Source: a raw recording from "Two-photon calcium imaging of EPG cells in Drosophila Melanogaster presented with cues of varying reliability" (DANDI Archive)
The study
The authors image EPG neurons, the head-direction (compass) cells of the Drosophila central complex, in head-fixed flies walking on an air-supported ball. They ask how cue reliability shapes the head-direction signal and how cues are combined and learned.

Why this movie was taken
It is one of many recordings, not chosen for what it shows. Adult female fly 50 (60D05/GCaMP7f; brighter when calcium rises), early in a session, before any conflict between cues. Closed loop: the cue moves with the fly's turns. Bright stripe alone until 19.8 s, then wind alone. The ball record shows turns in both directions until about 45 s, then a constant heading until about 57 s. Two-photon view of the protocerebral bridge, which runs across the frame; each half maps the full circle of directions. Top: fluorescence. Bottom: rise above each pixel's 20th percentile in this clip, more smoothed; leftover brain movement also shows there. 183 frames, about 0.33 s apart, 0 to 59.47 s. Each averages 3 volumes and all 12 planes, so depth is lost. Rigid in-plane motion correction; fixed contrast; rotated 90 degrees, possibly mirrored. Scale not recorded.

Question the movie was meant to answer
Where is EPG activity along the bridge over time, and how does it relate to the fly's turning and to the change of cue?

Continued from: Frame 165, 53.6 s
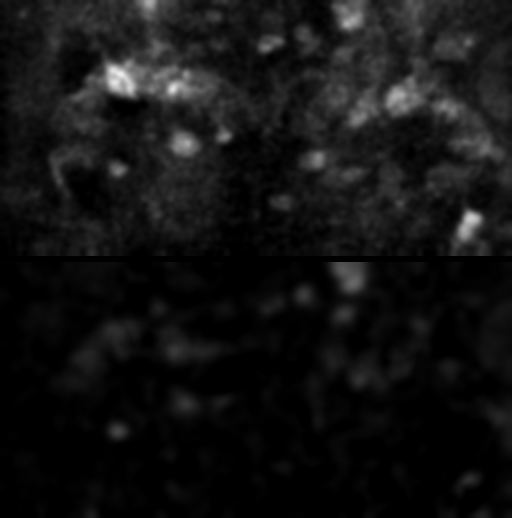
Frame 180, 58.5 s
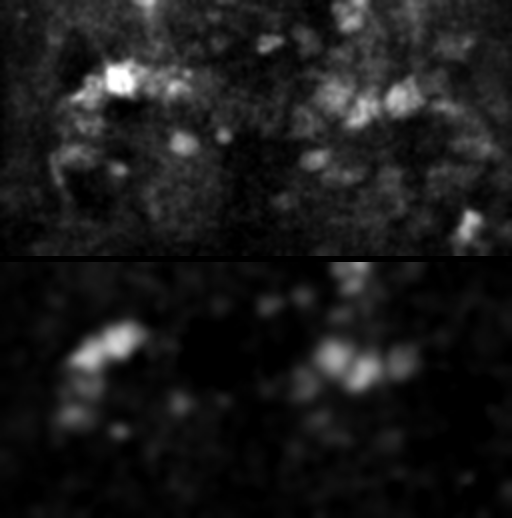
The compass falls almost silent, then rebuilds a strong bump near its 46.1 s position, around when recorded turning resumes. By 55.2 s EPG calcium shows no clear bump; only weak, shifting activity follows up to 55.9 s. Faint activity returns lateral to the first half's upper bend at 56.2–56.5 s and in matching medial glomeruli of the second half by 56.9 s. It strengthens at 57.5 s and nearly doubles by 57.8 s, when both bumps briefly lean about 40° toward the first half's midline. They swing back within a third of a second and are bright by 58.5 s, with weaker activity at the first half's lateral tip.

Renewed movement drive probably raises EPG firing, and recurrent excitation amplifies it. The ball record turns 19° between 57.0 and 58.5 s, in the sense of the brief lean, but the bump does not keep that displacement. As the bump re-forms, flanking glomeruli medial to the first half's upper bend and along the second half's outer curve lose their weak residual signal. This fits returning inhibition, probably involving Δ7 neurons, although the loss is small. Off-bridge spots stay fairly steady, so brain movement cannot explain the rebuilding.

Re-forming near the old site after a constant heading softens my claim that wind does not pin the bump: wind input may have restored it, though weak persistent activity or chance remains possible.

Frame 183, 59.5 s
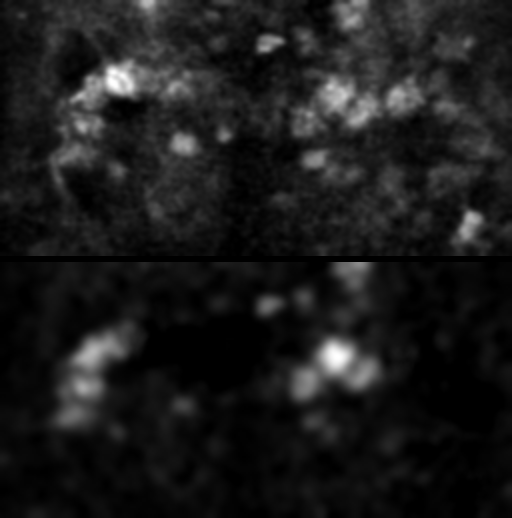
The compass bump first broadens slightly, then steps quickly to a nearby heading under unchanged wind. By 59.1 s EPG calcium has eased in the first half's upper bend, while weak activity appears just medial to it and along the second half's outer curve, a slight lean in both halves.

Within the next third of a second the lean reverses. The upper bend drops and the glomeruli toward the lateral tip gain, while the second half's peak surges in its medial glomeruli and its outer curve falls quiet. This matched step resembles the one before 29.1 s but is faster. Turning has resumed, so PEN drive is the likeliest cause, though the earlier lean could be noise. Loss of both flanks as the new peak grows fits renewed inhibition, probably involving Δ7 neurons.

The heading rebuilt by 58.5 s lasted under a second, so it is weak evidence that wind restored it. Still, the compass updates strongly without the stripe.

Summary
EPG neurons hold the fly's heading as a calcium bump that appears once in each bridge half. Local excitation and broad inhibition (known from other work) confine it, PEN neurons shift it, and sensory ring neurons anchor it. Here clear bumps in the two halves matched closely, and activity at opposite ends of one half fits wrap-around. Under the stripe, from 1 to 15 s, the bump followed the recorded heading almost one to one. From about 16 s it slipped, missing most of a 74° turn; at 18.6–19.3 s it jumped by about a third of the circle, back into register with the earlier relation to heading. Around 20.2 s, just after the switch, activity broke up and re-formed near its pre-jump site. Under wind it stayed put while the fly turned 130° (22.5–25.5 s), alternated between neighbouring positions (27–35 s), spread and resharpened (35–39 s), and crossed the wrap region (43–45 s). It relocated again at 45.1–45.7 s with no net turn. During the constant heading it faded, wandered weakly and was almost silent by 55 s. A strong bump returned from 57.5 s, as turning resumed, and stepped again by 59.5 s.

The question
Partly answered. Where EPG activity lies is clear: paired bumps used most of the bridge, as at 0, 17.3, 30.4 and 59.5 s. The heading record, sampled every 1.5 s, allows a coarse match to turning. Under the stripe the sum of bump angle and heading stayed within about 25° from 1.5 to 15 s, so the compass tracked well. Under wind no tracking was detectable: bump and heading agreed no better than in shuffled data (25.5–45 s), several shifts were larger than or opposite to the net turn, and one came without any. Turns that came and went between samples are missed. The stripe-matched position was lost within about half a second of the switch (19.9–20.3 s), but the compass had also slipped under the stripe (16–18.6 s). One switch therefore cannot show that the cue caused the loss. In two other flies given the same switch, the bump showed no comparable immediate breakup, and their compass did follow heading under wind late in the clip. This failure is therefore not general to wind.

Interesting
1. Separated sites shared activity before one prevailed (19.0 s), and the winner restored the earlier relation to heading under the stripe. A simple net turn would have moved the bump the other way, so this was probably a jump in which visual input corrected a slipped compass. Confidence: moderate for the jump, low to moderate for visual correction. Test: align faster or voltage imaging with continuous ball rotation, and rotate the stripe while the compass is slipped; silence Δ7 neurons, predicting longer coexistence.

2. Under wind the bump kept returning to similar sites whatever the fly did (21–35, 45.7, 58.5 s), even after near silence at 55 s. Preferred states of the recurrent circuit, wind input or chance could explain this. Confidence: high for the fading and the failure to track here, low for any stored heading. Test: repeat turns and pauses with wind on, off and rotated.

3. Some flanking glomeruli lost their weak residual signal as the bump rebuilt (56.5–59.5 s), suggesting that inhibition returns with activity. Confidence: low to moderate for the dimming, which is small, and low for Δ7. Test: co-express a calcium-insensitive marker, image Δ7 and EPG together across walking onsets, and block inhibitory receptors in EPGs.

